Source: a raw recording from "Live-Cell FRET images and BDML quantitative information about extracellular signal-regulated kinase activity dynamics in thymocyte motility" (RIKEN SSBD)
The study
Two-photon time-lapse imaging of mouse T-lineage cells carrying a nuclear FRET biosensor for ERK activity (Lck-EKAREV-NLS), in lymph node, an explanted thymic lobe and thymic slices. In the overlay experiments, sorted thymocyte subsets, with or without pretreatment with the MEK inhibitor U0126, were seeded onto unlabelled C57BL/6 thymic slices.

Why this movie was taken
It is one of several untreated control recordings of CD8 single-positive thymocytes, for comparison with U0126-pretreated cells filmed on other dates. Region: medulla according to the paper and raw file name; the archive title says cortex. Green is CFP + FRET; magenta is red-channel autofluorescence; blue is probably collagen second harmonic (channel identities inferred). Labelled cells should be few, smooth green discs about 5-7 µm across, possibly dim or hard to find. White or magenta bodies (dendritic cells according to the paper) and green specks or clusters are inferred to be host autofluorescence. Colour and brightness do not report ERK activity. Maximum projection of 11 planes 3 µm apart, so cells can enter or leave in depth; 16 frames, about 30.9 s apart, over 7.7 min, starting 7.2 min into acquisition; field 127 µm wide. Noisy, with scan streaks; drift is uncorrected.

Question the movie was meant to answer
How, if at all, do CD8 single-positive thymocytes move within the slice without MEK inhibition?

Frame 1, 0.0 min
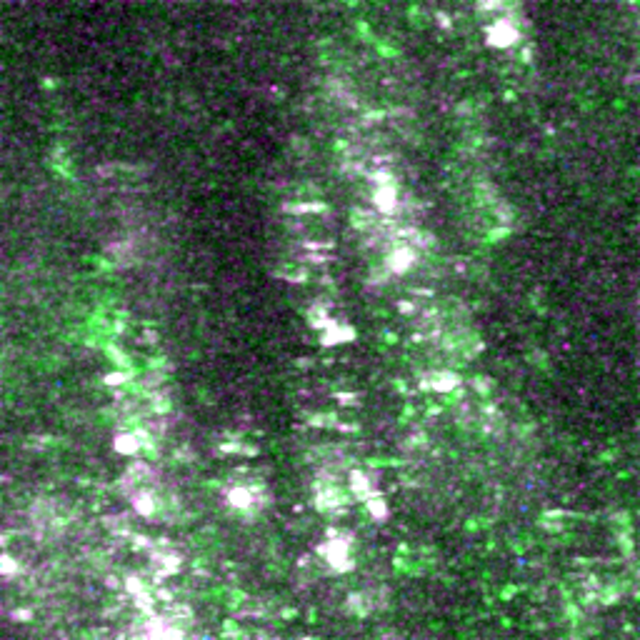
CD8 single-positive thymocytes have passed positive selection, and in intact thymus such cells normally crawl through the medulla, drawn there largely by CCR7 chemokines. They sample self-antigen on dendritic and epithelial cells, and strong TCR engagement can slow or arrest them while activating ERK through MEK. Here, sorted donor cells carrying a nuclear ERK biosensor have been laid on an unlabelled host slice with MEK left uninhibited, so their movement gives a baseline for U0126-treated cells. Because the sensor is nuclear, it would report the position of the nucleus but not the protrusions that pull the cell along, and its brightness here says nothing about ERK activity.

At the start, host tissue dominates. Compact bodies fluorescing in both the sensor and red channels, several with granular halos, are probably autofluorescent dendritic cells or macrophages loaded with lipofuscin-like material. Many have fainter or striped partners about 11 µm away along one shared direction, so some of the apparent bands are probably the same host cells caught more than once while the slice moved during the stack, and they should not be counted as separate cells. The sensor-channel strands and specks beside them are too thin or irregular for nuclei. The dark areas between are probably packed with unlabelled host thymocytes, though they could also be gaps in the tissue. I cannot confidently identify a smooth, sensor-only nucleus, so donor cells may be dim, deeper or absent, and one frame cannot show motility.

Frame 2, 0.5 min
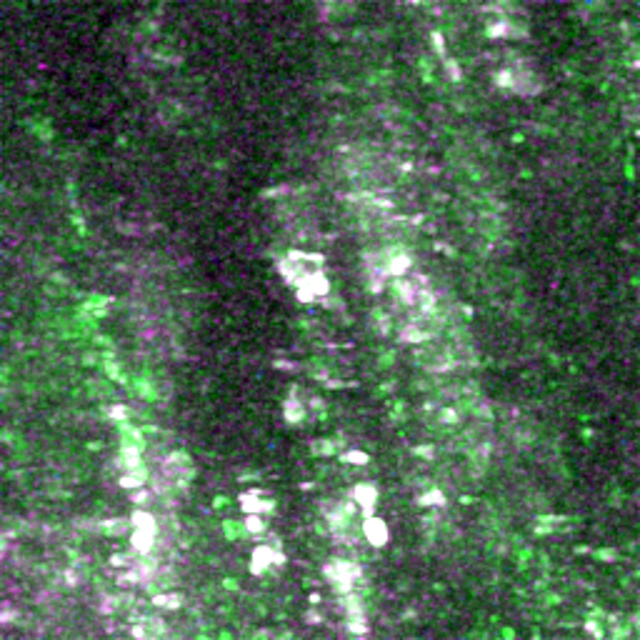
The slice itself seems to have shifted, so this interval does not yet show CD8 thymocyte crawling. The paired autofluorescent bodies and their neighbours moved the same way, and the upper and lower tissue fits a shared shift of about 6-9 µm. Host dendritic cells and macrophages rarely travel together, so tissue drift, including in depth, is the likelier cause. The central host cells fit a shift of similar size in the opposite direction about as well, so either the soft tissue deformed or the slice moved during the stack and each cell was caught at a different point of that motion.

One central host cell now has bright granules surrounding a darker centre, which fits a macrophage or dendritic cell with autofluorescent lysosomes packed around an unlabelled nucleus. It may be the bright central body of the first frame seen in another position and section.

A sensor-channel body about 5 µm across also appears beside the lower host cells. Its size would suit a thymocyte nucleus, but its outline is lumpy and I cannot trace it back, so it is only a candidate. Thymocytes past positive selection migrate at 12-16 µm/min in other work (PMC4528182), or 6-8 µm in this interval, much like the drift, so motility must be judged relative to nearby host cells.

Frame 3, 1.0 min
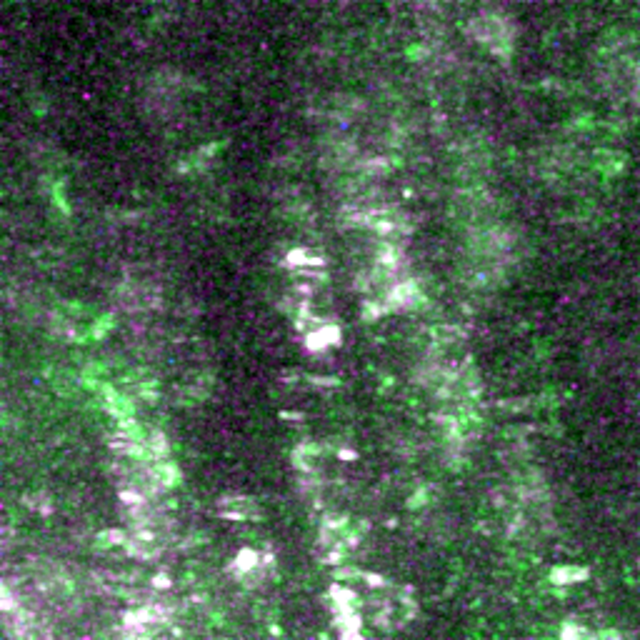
The slice is probably still settling or being displaced, and this interval again shows no crawling that can be assigned to a CD8 thymocyte. The central tissue fits two readings about equally well: the bright part of the granular host cell was carried about 10 µm toward the lower host cells, or the tissue hardly moved. Bright material now lies at both places, and the lower of the two is within about 3 µm of where the central body began the movie. The lower host tissue shifted only about 2 µm overall. One host cell caught twice as the slice moved back and forth during the stack would explain this better than a cell migrating 10 µm in 30 s.

Two pairs of very bright bodies vanished together, which also suggests tissue movement, partly in depth. The granular cell's ring has broken up, which probably reflects a different section through it rather than lysosomes redistributing.

The candidate nucleus from the last note is gone, and its departure could be drift or migration. A rounded sensor-channel body about 5 µm across now sits at the end of the strand of host signal. It could be a thymocyte nucleus or simply part of that strand, and without a traceable predecessor it gives no speed.

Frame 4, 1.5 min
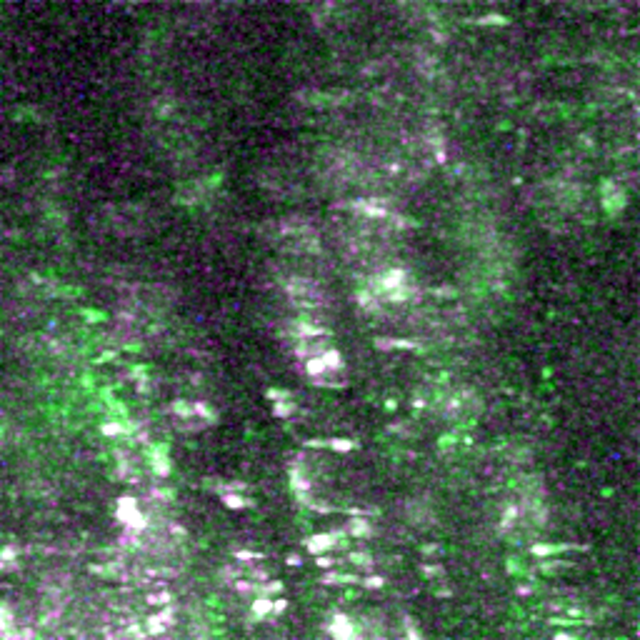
The tissue still seems to be moving or deforming, and no CD8 thymocyte can be seen crawling. The bright doublet in the central granular host cell keeps its paired form but lies about 5 µm nearer the lower host cells. The sensor-channel body ending the strand may have shifted about 3 µm the opposite way, as did the bright host clump across from it. Rigid drift alone cannot explain this; soft tissue deforming, or different depths coming into view, probably can.

That strand-end body is now a weaker donor candidate: it is jagged and carries red-channel signal at its lower edge, as host autofluorescence would.

A lumpy, roughly 5-7 µm sensor-rich body near the far margin has a plausible match about 6 µm back, shifted much like the doublet. Even if it is a thymocyte nucleus, it may simply have been carried.

Below the doublet, a thin autofluorescent arc now borders a dark area, perhaps a host cell process seen in a new section.

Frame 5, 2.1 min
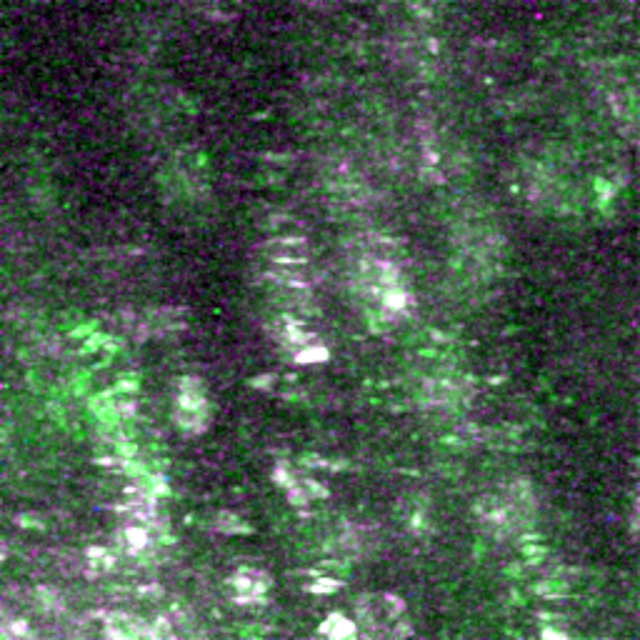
The tissue seems to have swung partly back, so the CD8 thymocyte baseline remains unmeasured. The bright doublet, now merged into a bar, lies about 3 µm back from the lower host cells. The strand-end sensor-channel body and the bright host clump nearby have plausible matches about 5 µm closer to them. Both displacements reverse those of the previous interval, which fits soft tissue rocking and deforming better than persistent crawling; striping through several host cells suggests that they also moved during the scan. The strand-end body travels with its host neighbour, further weakening it as a donor nucleus.

The far-margin candidate shifted only about 2 µm and now looks jagged, with a bright mixed-channel spot, so host autofluorescence is likelier there too.

Beside the strand, two host spots have given way to a granular oval about 7 by 11 µm, probably a phagocyte seen in a new section. The thin arc has become separate clumps, so my suggestion of a host cell process is now doubtful.

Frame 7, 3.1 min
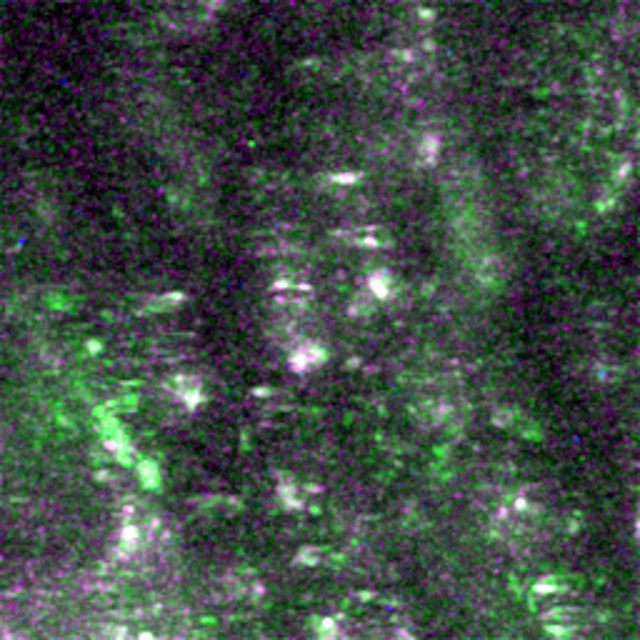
The host cells now return to nearly the same place in each frame, which makes slow or arrested cells easier to judge, but no CD8 thymocyte is clearly crawling. The central doublet, the granular oval beside the strand and the bright host clump below it all stayed within about 2 µm over this minute. The slice is not still, however: host bodies continue to show striped partners about 15 µm away in one direction, as expected if it still moves during each stack. Sensor-channel signal averaged over the field fell by about 15%, the doublet dimmed and several lower host bodies disappeared, so the tissue is probably also shifting in depth, though bleaching may contribute.

Against this calmer background, the strand-end body resolved into a rounded, mainly sensor-channel object about 5 µm wide, most disc-like halfway through. I discounted it too firmly before: it is again a plausible donor nucleus, though a swelling of the autofluorescent strand, which still touches it, would look similar. It moved only about 1-2 µm in the last 30 s, no more than the nearby host cells, and lengthened slightly. If it is a thymocyte, it is pausing or confined here. Contact with an antigen-presenting cell could cause that, as could poor viability, but no such contact can be identified.

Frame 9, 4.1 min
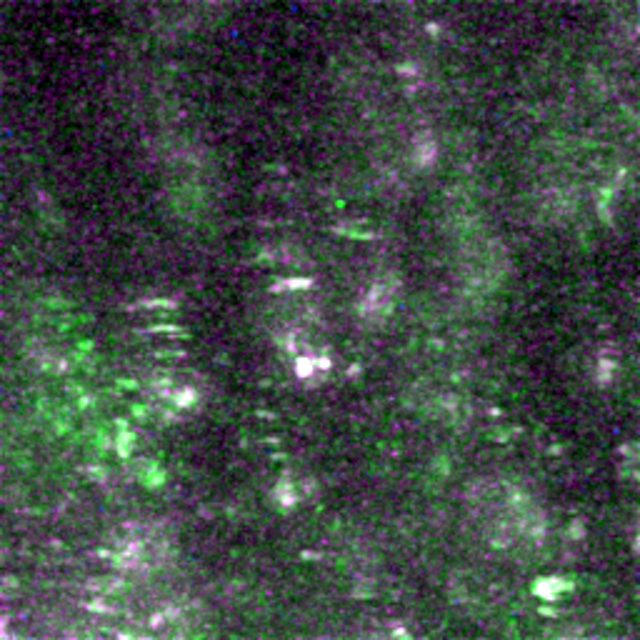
CD8 thymocyte crawling still cannot be shown: the best candidate held its place among its host neighbours. The rounded body at the strand's end moved about 2 µm and came partly back, finishing within 1 µm of its start. The central doublet and the granular oval beside the strand also stayed within about 2 µm, so nothing suggests active movement by the candidate.

The slice is probably still shifting in depth. The doublet brightened and resolved into two compact bodies, while the bright host cell above it and the clump below the strand faded into diffuse haze. Tilting or uneven deformation would explain such opposite changes better than cells all altering their fluorescence within a minute. The fading of the field as a whole has nearly stopped.

The strand was still largely continuous halfway through, then broke into clumps, probably as its parts left the imaged depth. Its end body now stands apart as a roughly round, mainly sensor-channel object about 5 µm wide, although its edge is fuzzy. This is its most nucleus-like appearance so far and mildly favours a thymocyte. A detached piece of the fading strand could look the same, so its identity, and any arrest, remain unproven.

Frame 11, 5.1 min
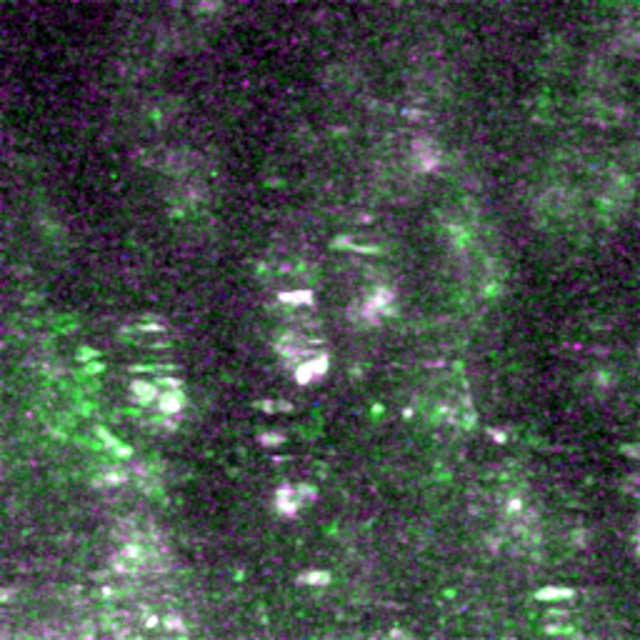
The best candidate for a CD8 thymocyte nucleus disappeared without visibly crawling away, so the baseline still contains no measurable migration. Halfway through, the body at the strand's end was still rounded, mainly in the sensor channel and about 6 µm across, within 1 µm of its earlier place. Thirty seconds later only dim haze remained there, while the strand persisted as an oblique rod. Its loss apart from the strand mildly favours a separate nucleus over a piece of the strand. The cell may have moved out in depth, but tilting tissue could equally have removed it.

Depth change is likely, because the granular oval brightened into two rounded lobes and the clump below the doublet sharpened into a cup around a dimmer centre. The latter fits a phagocyte with autofluorescent lysosomes beside an unlabelled nucleus.

A compact sensor-channel spot appeared near the doublet, but at 2-3 µm it is probably too small for a whole nucleus.

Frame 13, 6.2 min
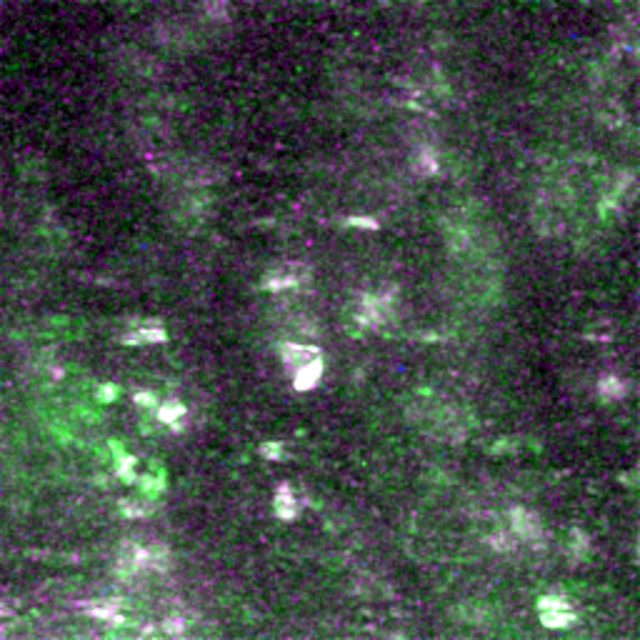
The candidate CD8 thymocyte had probably only left the imaged depth, because sensor-channel signal returned at the strand's end halfway through and stayed within about 1 µm of that spot afterwards. This undercuts my suggestion that its separate loss favoured a nucleus: it is now ragged and joins the strand around a dark gap, which fits host material better.

Between the strand and the granular oval, a body about 4 µm across has appeared. Its nearest plausible predecessor lay some 7 µm away 30 s earlier, while the oval's lobes and the central doublet moved only about 1 µm. If they are one object, this would be crawling at about 14 µm/min, but a new host granule coming into view would look the same, and its core is mixed-channel.

The doublet is now a single mass below a thin bright rim around a dimmer centre, consistent with a phagocyte sectioned differently. The small spot beside it vanished, leaving no track.

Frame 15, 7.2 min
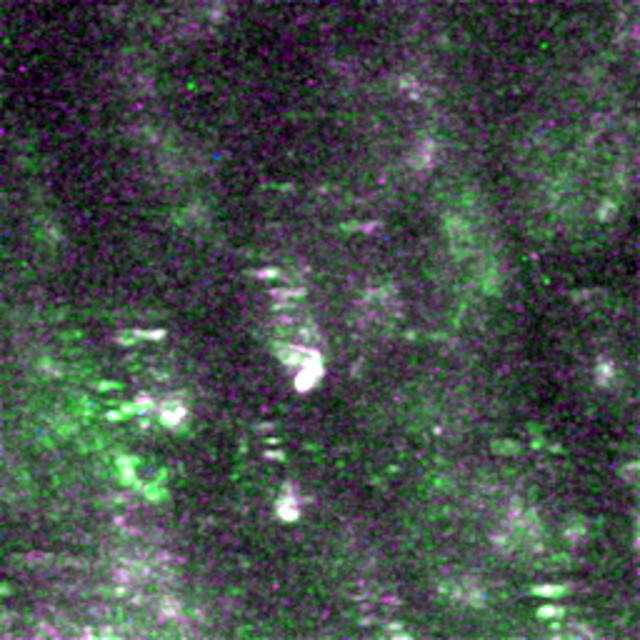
The slice is still shifting in depth, and the one hint of CD8 thymocyte crawling has now weakened. The 4 µm body between the strand and the granular oval was lost halfway through, when a sensor-rich patch lay about 8 µm away on the strand side of the oval. A thin streak then reappeared within about 2 µm of the body's old place while fragments persisted near the patch. Host granules entering and leaving the imaged volume explain this better than the 14 µm/min track I considered.

The strand and its end body shifted together by about 2-4 µm, then partly returned, while the central doublet and the oval's brighter lobe stayed within about 1 µm. They now form one continuous cup around a dark gap, which strongly favours host material for the end body. This is probably autofluorescent cytoplasm curving around an unlabelled nucleus, so its stillness should not be read as thymocyte arrest.

Granular bands above the doublet and striping of the far lower body also fit tissue motion. No donor nucleus is identifiable.

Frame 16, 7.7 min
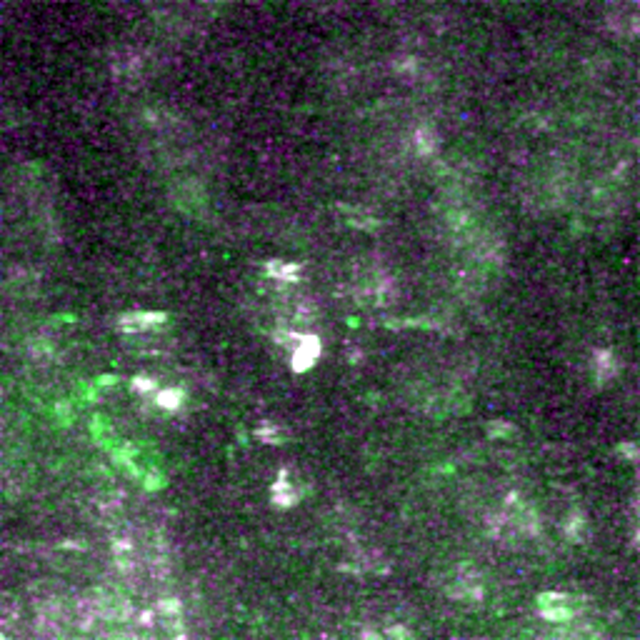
The slice moved again, and the recording ends without a CD8 thymocyte whose crawling can be measured. The central doublet, both the bar-like body and the granular oval near the strand, and the clump below the doublet all shifted about 2-3 µm the same way. Widely separated host phagocytes would not migrate in step, so the tissue carried them. The strand's end moved less, about 2 µm, so deformation probably continues.

The oval, the doublet and the clump each have a striped partner about 12-17 µm away in nearly the same direction, and the bar-like body is the oval's. These partners are probably the same phagocytes caught a second time while the slice moved during the stack, so they add neither separate cells nor independent evidence of motion.

The strand is now an oblique rod nearly 20 µm long, with its end body still continuous with it. The cup's far arm has gone, so my suggestion of cytoplasm curving around a nucleus looks doubtful, but the continuity still favours host material, perhaps a stromal process or fibre.

A sensor-channel spot about 2.5 µm across appeared beside the doublet, too small for a whole nucleus and without a predecessor. Donor cells may be absent, dim or out of depth, so this control shows neither migration nor arrest.

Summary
CD8 single-positive thymocytes normally crawl through the medulla, guided partly by CCR7 ligands, and sample self-antigen on dendritic and epithelial cells. TCR engagement can slow them and activate ERK through MEK. Donor cells here had MEK uninhibited, but no donor nucleus could be identified; the movie mainly shows the host slice.

From 0 to about 2 min, autofluorescent host cells, probably phagocytes, shifted by several micrometres, partly together and partly unequally, as expected if soft tissue was drifting and deforming. Throughout, many host bodies had fainter or striped partners about 10-18 µm away in one shared direction, so the slice probably also moved during each stack and the same cells were caught more than once. Sensor-channel signal averaged over the field fell by about 30% by 4.1 min and then levelled off, probably through a depth shift, with bleaching a possible contributor. From 3.1 min, the central doublet, granular oval and lower clump largely kept their places. A rounded sensor-channel body about 5-6 µm wide at the end of the host strand was the best nuclear candidate, especially at 4.1-4.6 min. It vanished by 5.1 min and was back at 6.2 min joined to the strand. By 7.7 min it was continuous with an oblique rod nearly 20 µm long, so it was probably host material.

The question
This movie does not answer the question. It yields no speed, path or arrest time for CD8 thymocytes. The early displacements (0 to 2.1 min) were shared by host cells, reversed, or could be read in either direction, so slice motion explains them better than crawling. The strand-end body looked most like a nucleus at 4.1-4.6 min and stayed near its neighbours, but the 6.2 and 7.7 min frames favour host material, so its stillness is not evidence of arrest. The possible 14 µm/min movement at 6.2 min lost support at 7.2 min. In another untreated CD8 recording, a smooth disc about 4 µm wide, probably a donor nucleus, stayed recognisable for more than 14 min; nothing here persists like that. A nucleus that bright would probably have been recognised in this noisy field, but a dim one could be missed. Failure to find donor cells is not evidence of immobility, and the movie cannot serve alone as a baseline for U0126.

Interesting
1. Several host cells, probably phagocytes, stayed within about 5 µm from 3.1 to 7.7 min. They may be resident cells anchored in the stroma, offering thymocytes fixed contact sites. I am moderately confident that they stayed, but less sure of their identity or number, because some are probably imaged twice. Longer drift-corrected imaging of single planes with CD11c or macrophage reporters would test this.

2. The central host cell appeared as a doublet at 1.5 min, a mass beneath a rim around a dimmer centre at 6.2 min, and a single dense mass at 7.7 min. Lysosomes could be clustering or cargo from a dying thymocyte compacting, but a changed section, or overlapping views of a moving cell, is likelier. Unprojected stacks with a lysosomal dye and an apoptosis marker would separate these.

3. The oblique strand is richer in sensor-channel signal than the phagocytes, suggesting a different autofluorescent source, perhaps a stromal process or elastic fibre. I am fairly confident of the difference, but not of the source. Spectral imaging of a slice without donor cells, then keratin and elastin staining, would test it.

